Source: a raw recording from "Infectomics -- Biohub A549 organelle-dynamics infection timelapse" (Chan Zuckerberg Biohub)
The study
Live A549 human lung adenocarcinoma cells carrying a fluorescent organelle reporter are imaged in 3D over time on Mantis, a label-free and light-sheet microscope, when uninfected, or infected with Zika or dengue virus.

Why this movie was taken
It is one of 6 Zika fields (MOI 5, well B2) in a collection that also has 12 uninfected and 12 dengue fields with this marker. Nobody chose it for what it shows, and it may be uneventful. Top panel: fluorescence, green = G3BP1, a cytosolic protein that gathers in stress granules. A viral sensor (magenta) is listed, but this well shows only background there, so the cells appear to lack it; no channel reports which cells are infected. Bottom panel: label-free phase of the same field, one plane. 44 frames, 27.6 min apart, from 4 h to 23.8 h after infection (taking the archive's 'hours post perturbation' as the first frame); 0.183 µm per pixel. Fluorescence is a projection that may not span the cells' whole depth, shown with gamma 0.7 and fixed contrast; the brightest parts can saturate. Bleaching, drift and focus are uncorrected. Fields of one well may overlap.

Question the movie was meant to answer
Does the distribution or brightness of G3BP1, or the cells' appearance in phase, change over these hours after adding Zika virus, and if so when and in which cells?

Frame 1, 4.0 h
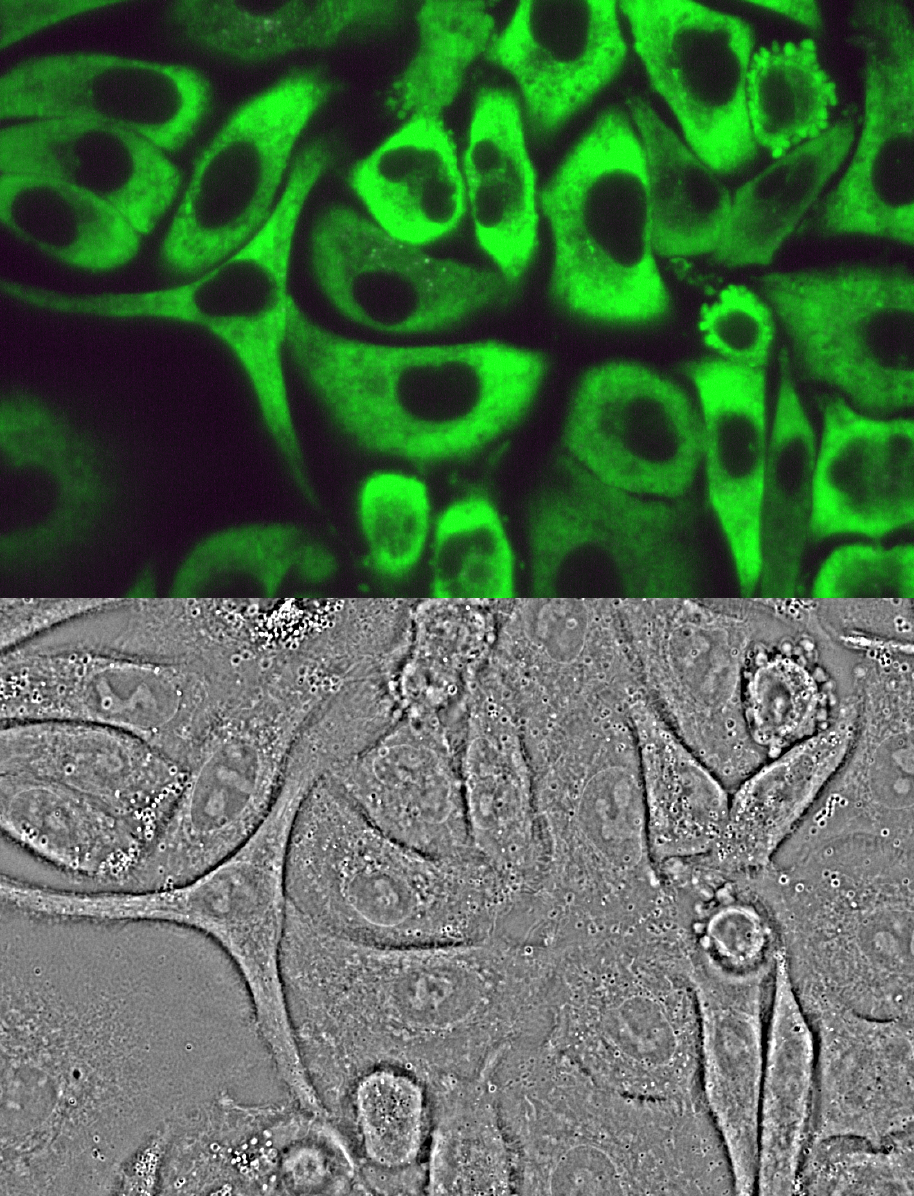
These A549 lung epithelial cells carry fluorescent G3BP1, an RNA-binding protein that normally stays dispersed in the cytosol. From other work, when stress kinases such as PKR, which senses double-stranded viral RNA, phosphorylate eIF2α, translation initiation stalls, and G3BP1 condenses with the released mRNAs into stress granules. Zika copies its RNA in remodelled ER membranes, which helps hide it from sensors, and its proteins are reported to bind G3BP1 and limit granule assembly. The movie therefore asks whether infection triggers granules, suppresses them or eventually damages the cells.

At 4 h, most cells look unstressed: G3BP1 fills the cytoplasm smoothly and is excluded from nuclei, where phase shows distinct nucleoli. A few cells contain small, faint puncta, notably the dim cell below a pair that each show two nuclear profiles, but nothing resembles a full stress granule response. G3BP1 brightness differs widely between neighbours, probably reflecting reporter expression and cell thickness rather than infection. Most cells are spread and attached, but two are rounded and covered in blebs that contain G3BP1. They may be dying, though this early, one frame cannot tie that to Zika or exclude another cause of blebbing. No channel identifies infected cells.

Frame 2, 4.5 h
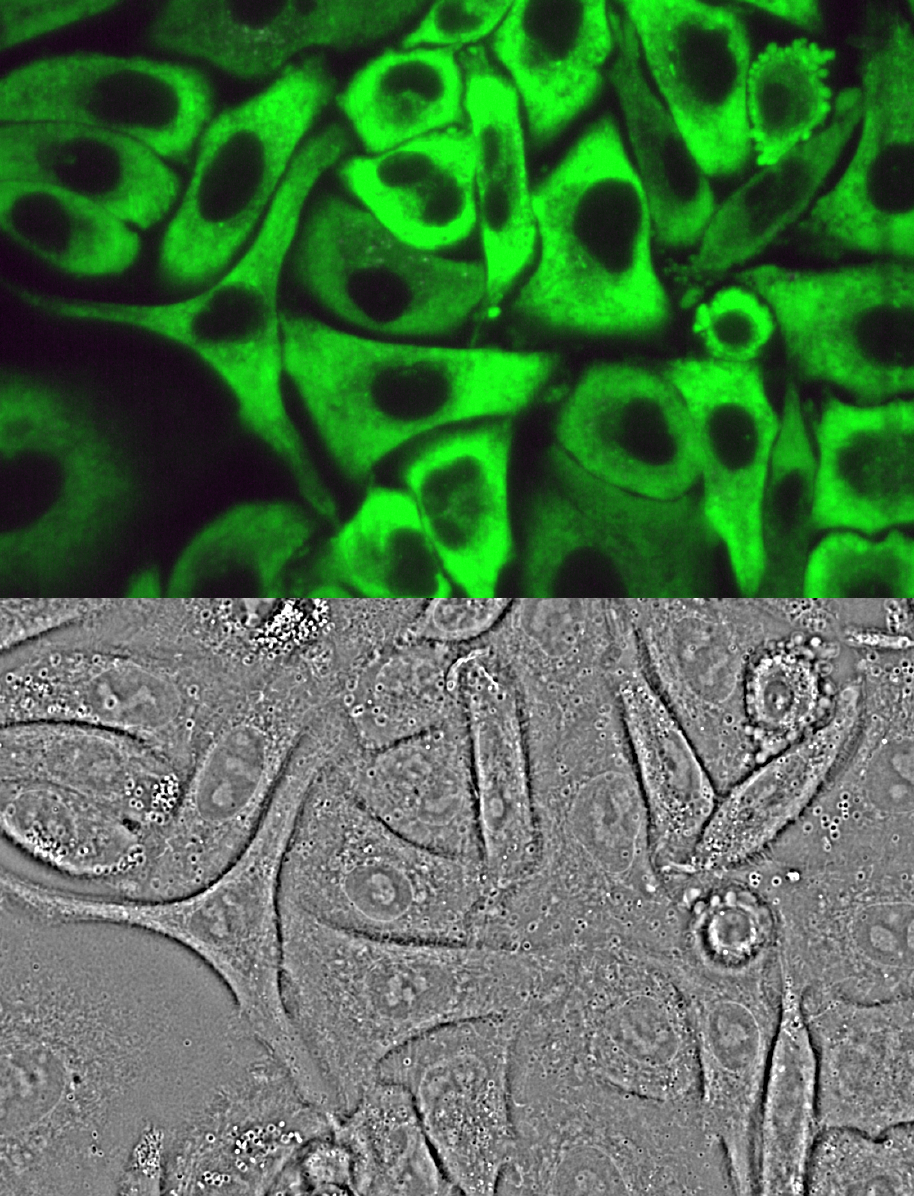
The cells are mainly moving and changing how firmly they spread, with no stress granule response. The two compact, G3BP1-bright cells at the lower edge have flattened into a closely apposed pair with broad cytoplasm. Just above the binucleate pair, a bumpy, blebbing mass has given way to two smooth, spread cells. Both pairs may be daughters re-adhering after mitosis, when cortical blebbing is common, although no division was captured. This recovery shows that blebbing here need not mean death. The two ringed, blebbed cells stay rounded, so their fate is still open. Meanwhile, the right-hand binucleate cell narrows and its edges become steeper in phase, probably as it retracts laterally.

G3BP1 stays diffuse and cytoplasmic throughout. The puncta in the dim cell persist but also show signal in the viral-sensor channel, so they are more likely autofluorescent vesicles than the incipient G3BP1 granules my first note left possible.

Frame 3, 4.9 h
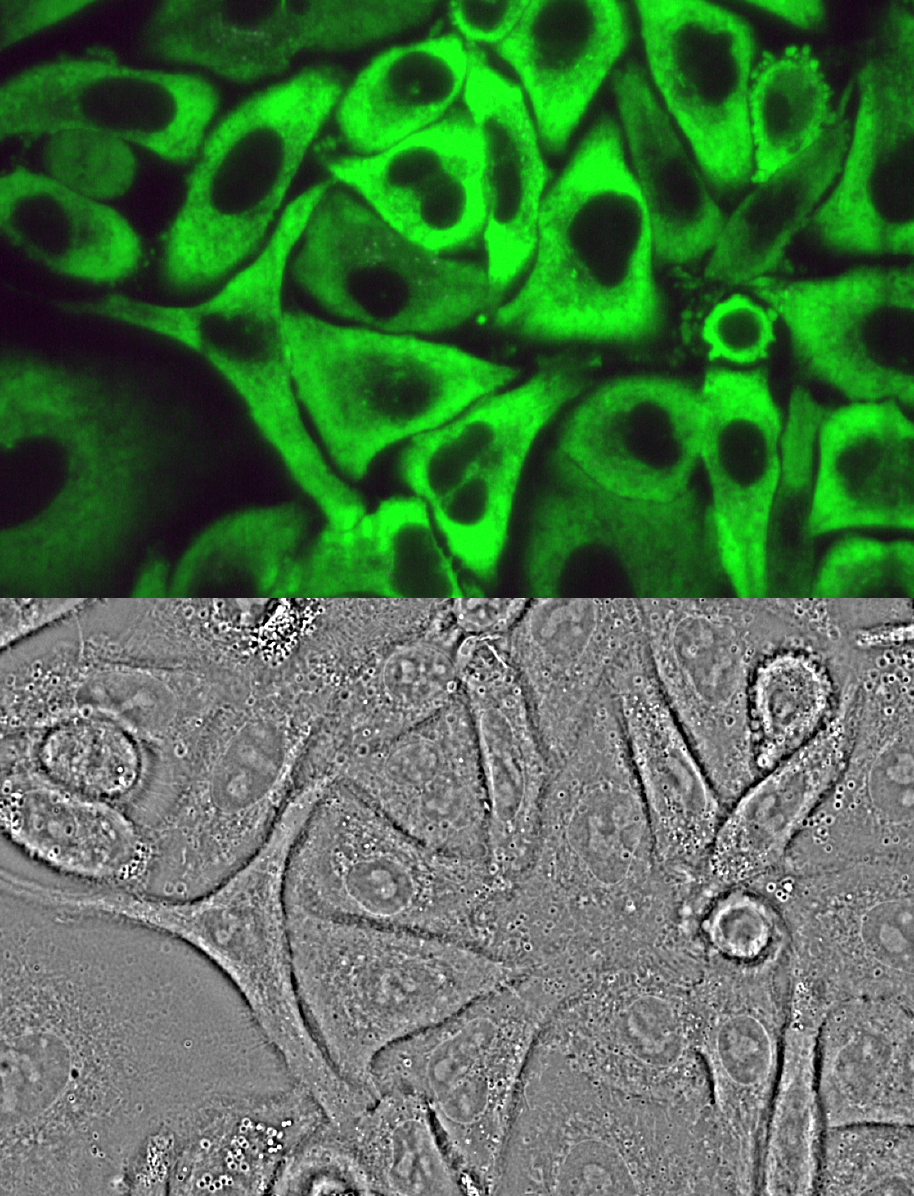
One cell in the left-hand stack of three has probably entered mitosis. Spread at 4.5 h with a clear nucleus, it is now a compact, steep-edged ball, and G3BP1 fills its interior with no excluded nucleus. Breakdown of the nuclear envelope would let the cytosolic protein mix through the former nuclear space. Rounding before death remains possible, but the smooth outline and absence of blebs favour mitosis; two daughters would settle it. Its dimmer signal may only mean the projection misses part of a taller cell.

Elsewhere the cells trade space: the large triangular cell withdraws its pointed end while the cell below extends a broad protrusion toward the gap. That lower cell's nucleus now appears as two lobes or two nuclei separated by a G3BP1-containing strip. Of the two ringed cells, the upper has elongated and its blebs have shrunk, and the lower remains rounded. G3BP1 stays diffuse, with no stress granule response.

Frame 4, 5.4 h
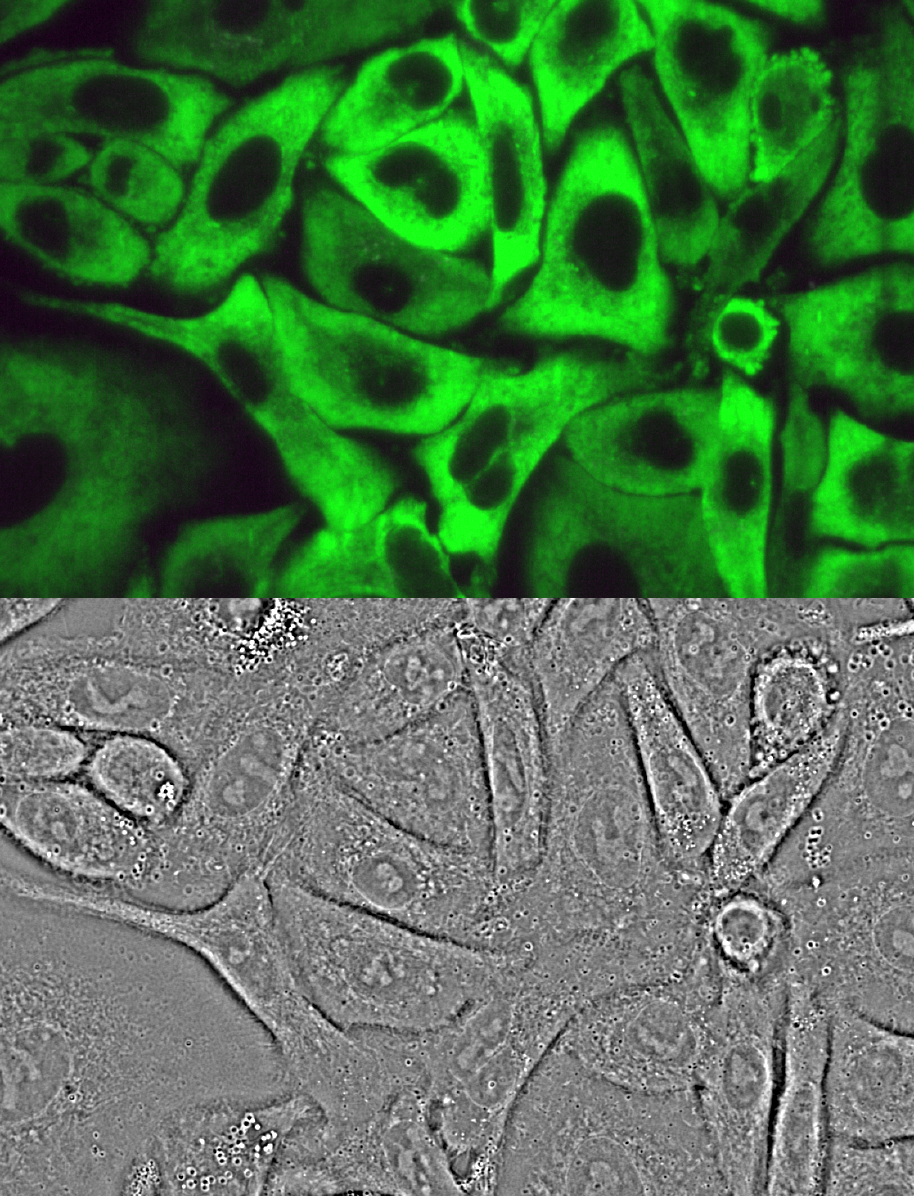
The rounded cell in the left-hand stack has completed at least nuclear division, confirming the mitosis suggested at 4.9 h. Two smaller, adjacent cells now occupy its place, each with a dark central region that excludes G3BP1. This suggests that nuclear envelopes have re-formed around both chromosome sets and restored the barrier, so this cell is still cycling, whatever its infection status.

Nearby cells keep remodelling their adhesions. The spindle-shaped cell has pulled in its long upper arm to a blunt stub and broadened its lower body. The triangular cell has lost its lower corner and extended into the vacated space, probably through local detachment and actin-driven spreading.

The nuclear profiles of the left-hand "binucleate" cell now merge into one kidney-shaped outline, so my earlier reading may have mistaken a bent or lobed nucleus for two. Both ringed cells remain rounded and blebbed. G3BP1 stays diffuse, with no evident stress granule response.

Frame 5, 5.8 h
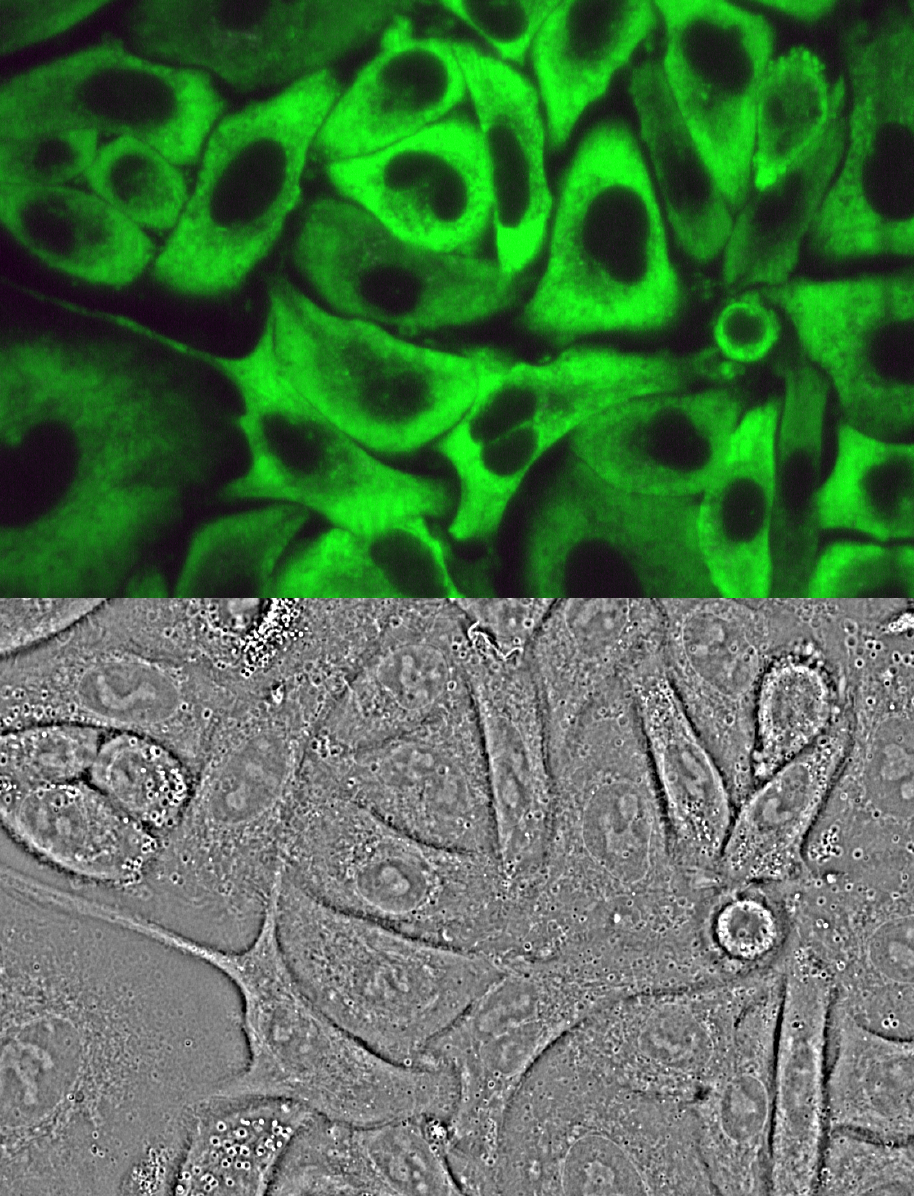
The spindle-shaped cell beside the large gap is translocating: its nucleus has moved about one nuclear length away from its long tail, and most of the cytoplasm has followed. The tail has thinned to a fibre, the blunt stub has withdrawn, and the free edge now curves inward between anchored corners while a new lamella reaches into the gap. Actomyosin contraction probably pulls the body forward while older adhesions hold the rear.

In the kidney-nucleus cell, the notch has deepened and fills with G3BP1-containing cytoplasm, probably where the centrosome and Golgi sit. In the cell below, two nuclear profiles still lie either side of a thin cytoplasmic strip, which has turned as they rotated together; this favours two nuclei.

The lower ringed cell has lost most of its blebs but stays round, so it has neither disintegrated nor respread. The mitotic daughters fit more closely against their neighbours. G3BP1 remains diffuse, with no sign of stress granule assembly.

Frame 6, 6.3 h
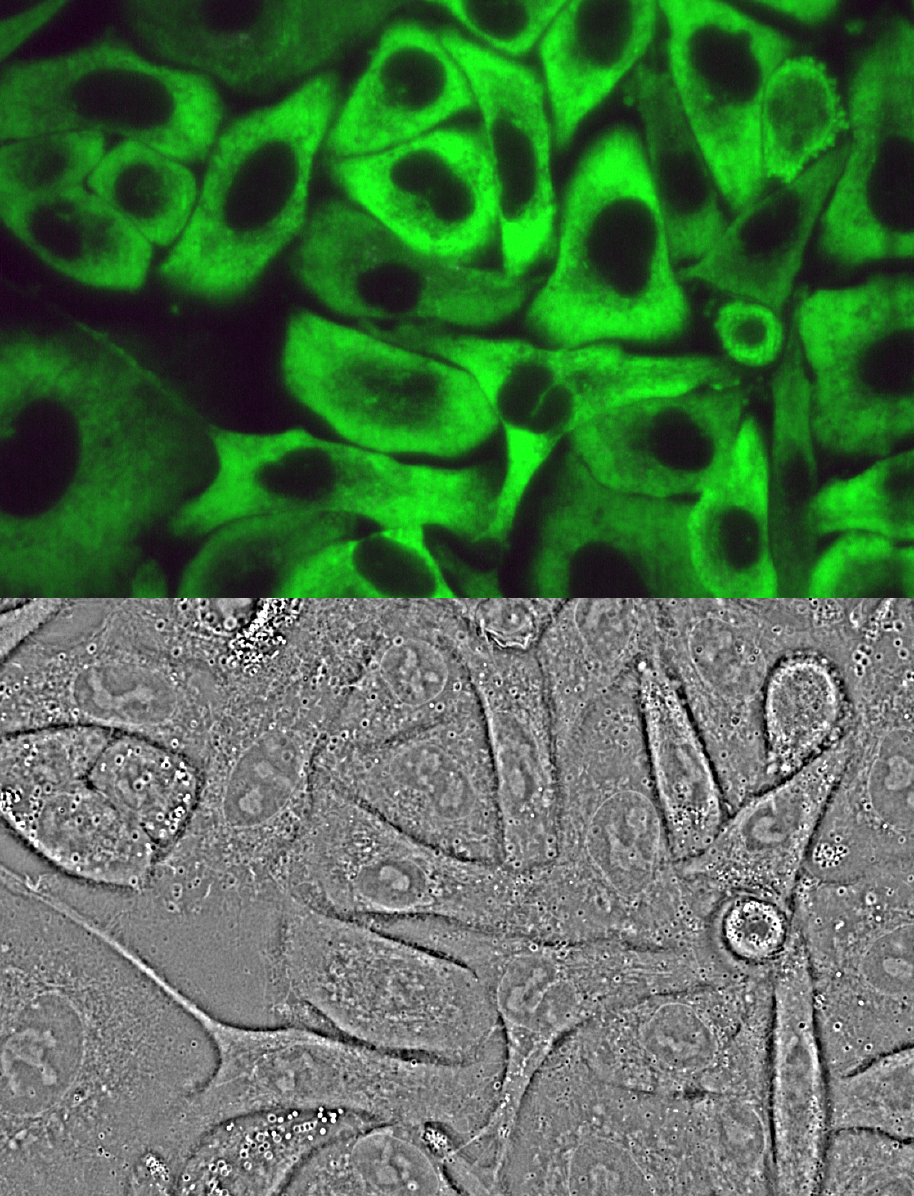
The spindle-shaped cell has released its upper anchorage and drawn its body down along the lower side of the gap, while its long tail remains stretched behind. Loss of that adhesion under actomyosin tension probably explains how its inward-curved edge straightened within one interval. The oval cell it had partly bordered now faces the gap with a blunt, free end, and the cell with the divided nuclear profile sends a dim, thin protrusion leftward above it as its lower body narrows to a stalk.

In that cell, the G3BP1-containing strip now ends partway across the nuclear area. This weakens my reading of two nuclei: a single deeply folded nucleus, or overlapping nuclei, would also fit. The kidney-shaped nucleus has a shallower notch, so its bending is at least partly reversible.

The dim cell below the upper ringed cell spreads into a triangle, but both ringed cells stay rounded. G3BP1 remains diffuse, with only sparse, faint puncta and no stress granule response.

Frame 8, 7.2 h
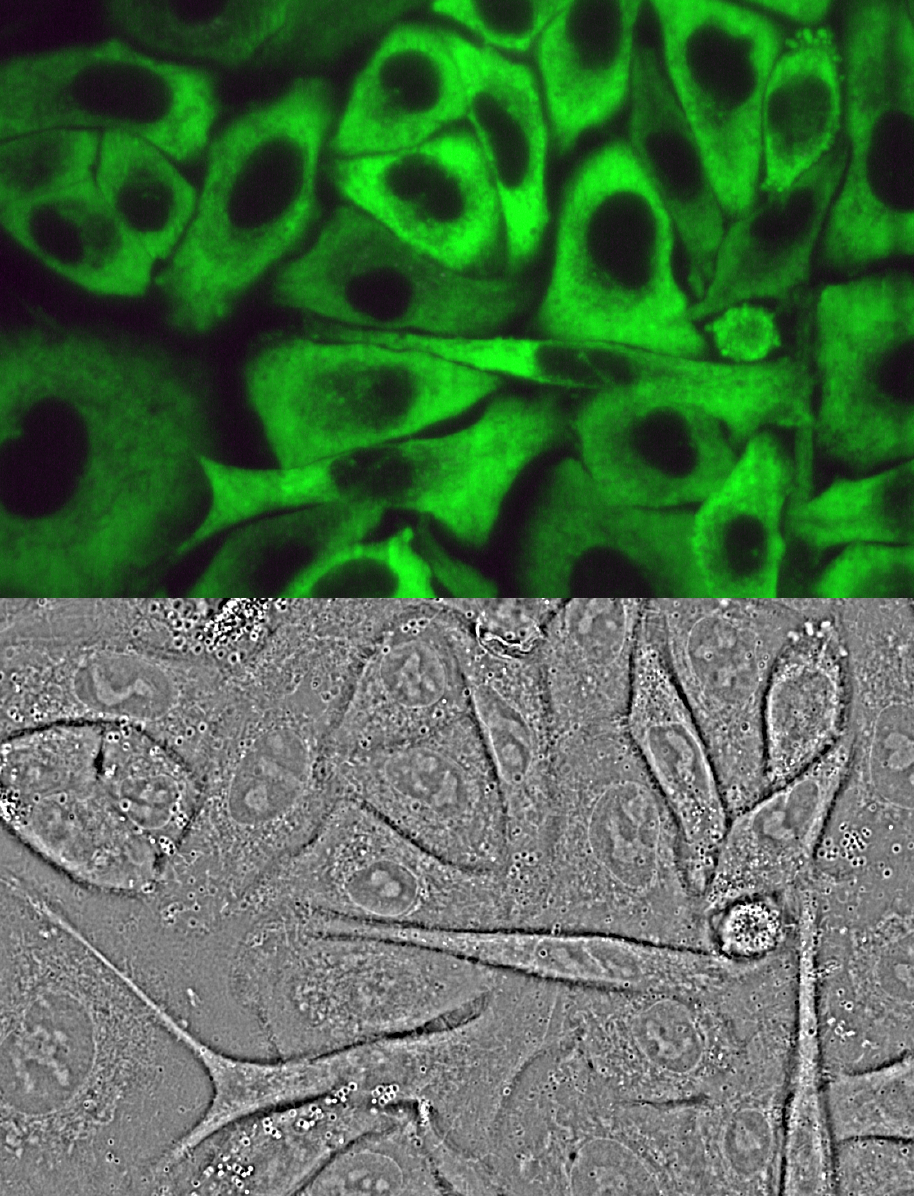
The cell with the divided nuclear profile has given up its lower anchorage and become a narrow bipolar spindle. Its stalk first shortened and tapered, then disappeared as the body drew into line with its left and right arms. The nuclear area stretched along the same axis, probably because actomyosin tension and lateral narrowing compress it. A thin line still runs partway across it, so a fold and two overlapping nuclei remain possible.

The cell with the long tail takes over the vacated ground. Its front has broadened into a lamella while the tail stays anchored, and G3BP1 signal now overlies its nuclear area, suggesting a fold or overlapping cytoplasm. The oval cell spreads into the open gap on its other side.

The lower ringed cell is covered in small G3BP1-containing blebs again, so its earlier smoothing was not steady recovery. The upper one elongates, with its blebs most prominent at the upper end. Renewed cortical blebbing does not establish death or infection. Elsewhere G3BP1 remains diffuse, with no stress granule response.

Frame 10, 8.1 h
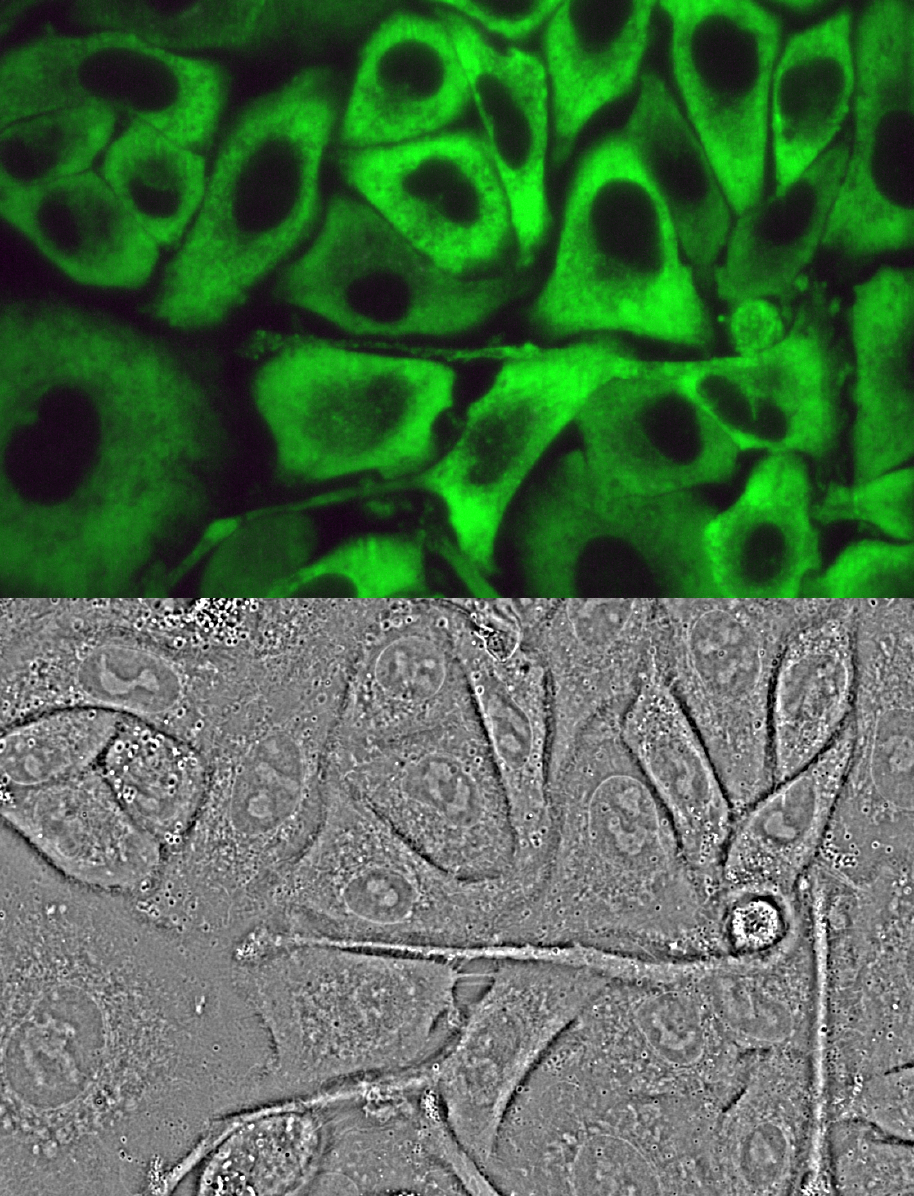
Two neighbouring cells complete the next step of migration: each carries its body forward and leaves a rear process behind. The bipolar cell moves toward the lower ringed cell and respreads there, while its opposite arm thins into a long, beaded tail. Its nucleus shortens and widens as lateral squeezing eases. A wedge of G3BP1-containing cytoplasm now enters from one side between lobes that still appear joined, favouring one folded nucleus over two. The cell with the long tail releases that anchorage by 7.7 h, then shifts more than a nuclear length away, leaving another thin process. Its departure, with retraction of the oval cell's pointed end, opens a gap still crossed by fine strands.

The upper ringed cell has lost its blebs and lies smooth and elongated around a clear nucleus, so its blebbing was reversible. The lower one stays rounded, with small G3BP1-containing fragments nearby, possibly shed blebs. Elsewhere G3BP1 remains diffuse, with no stress granule response.

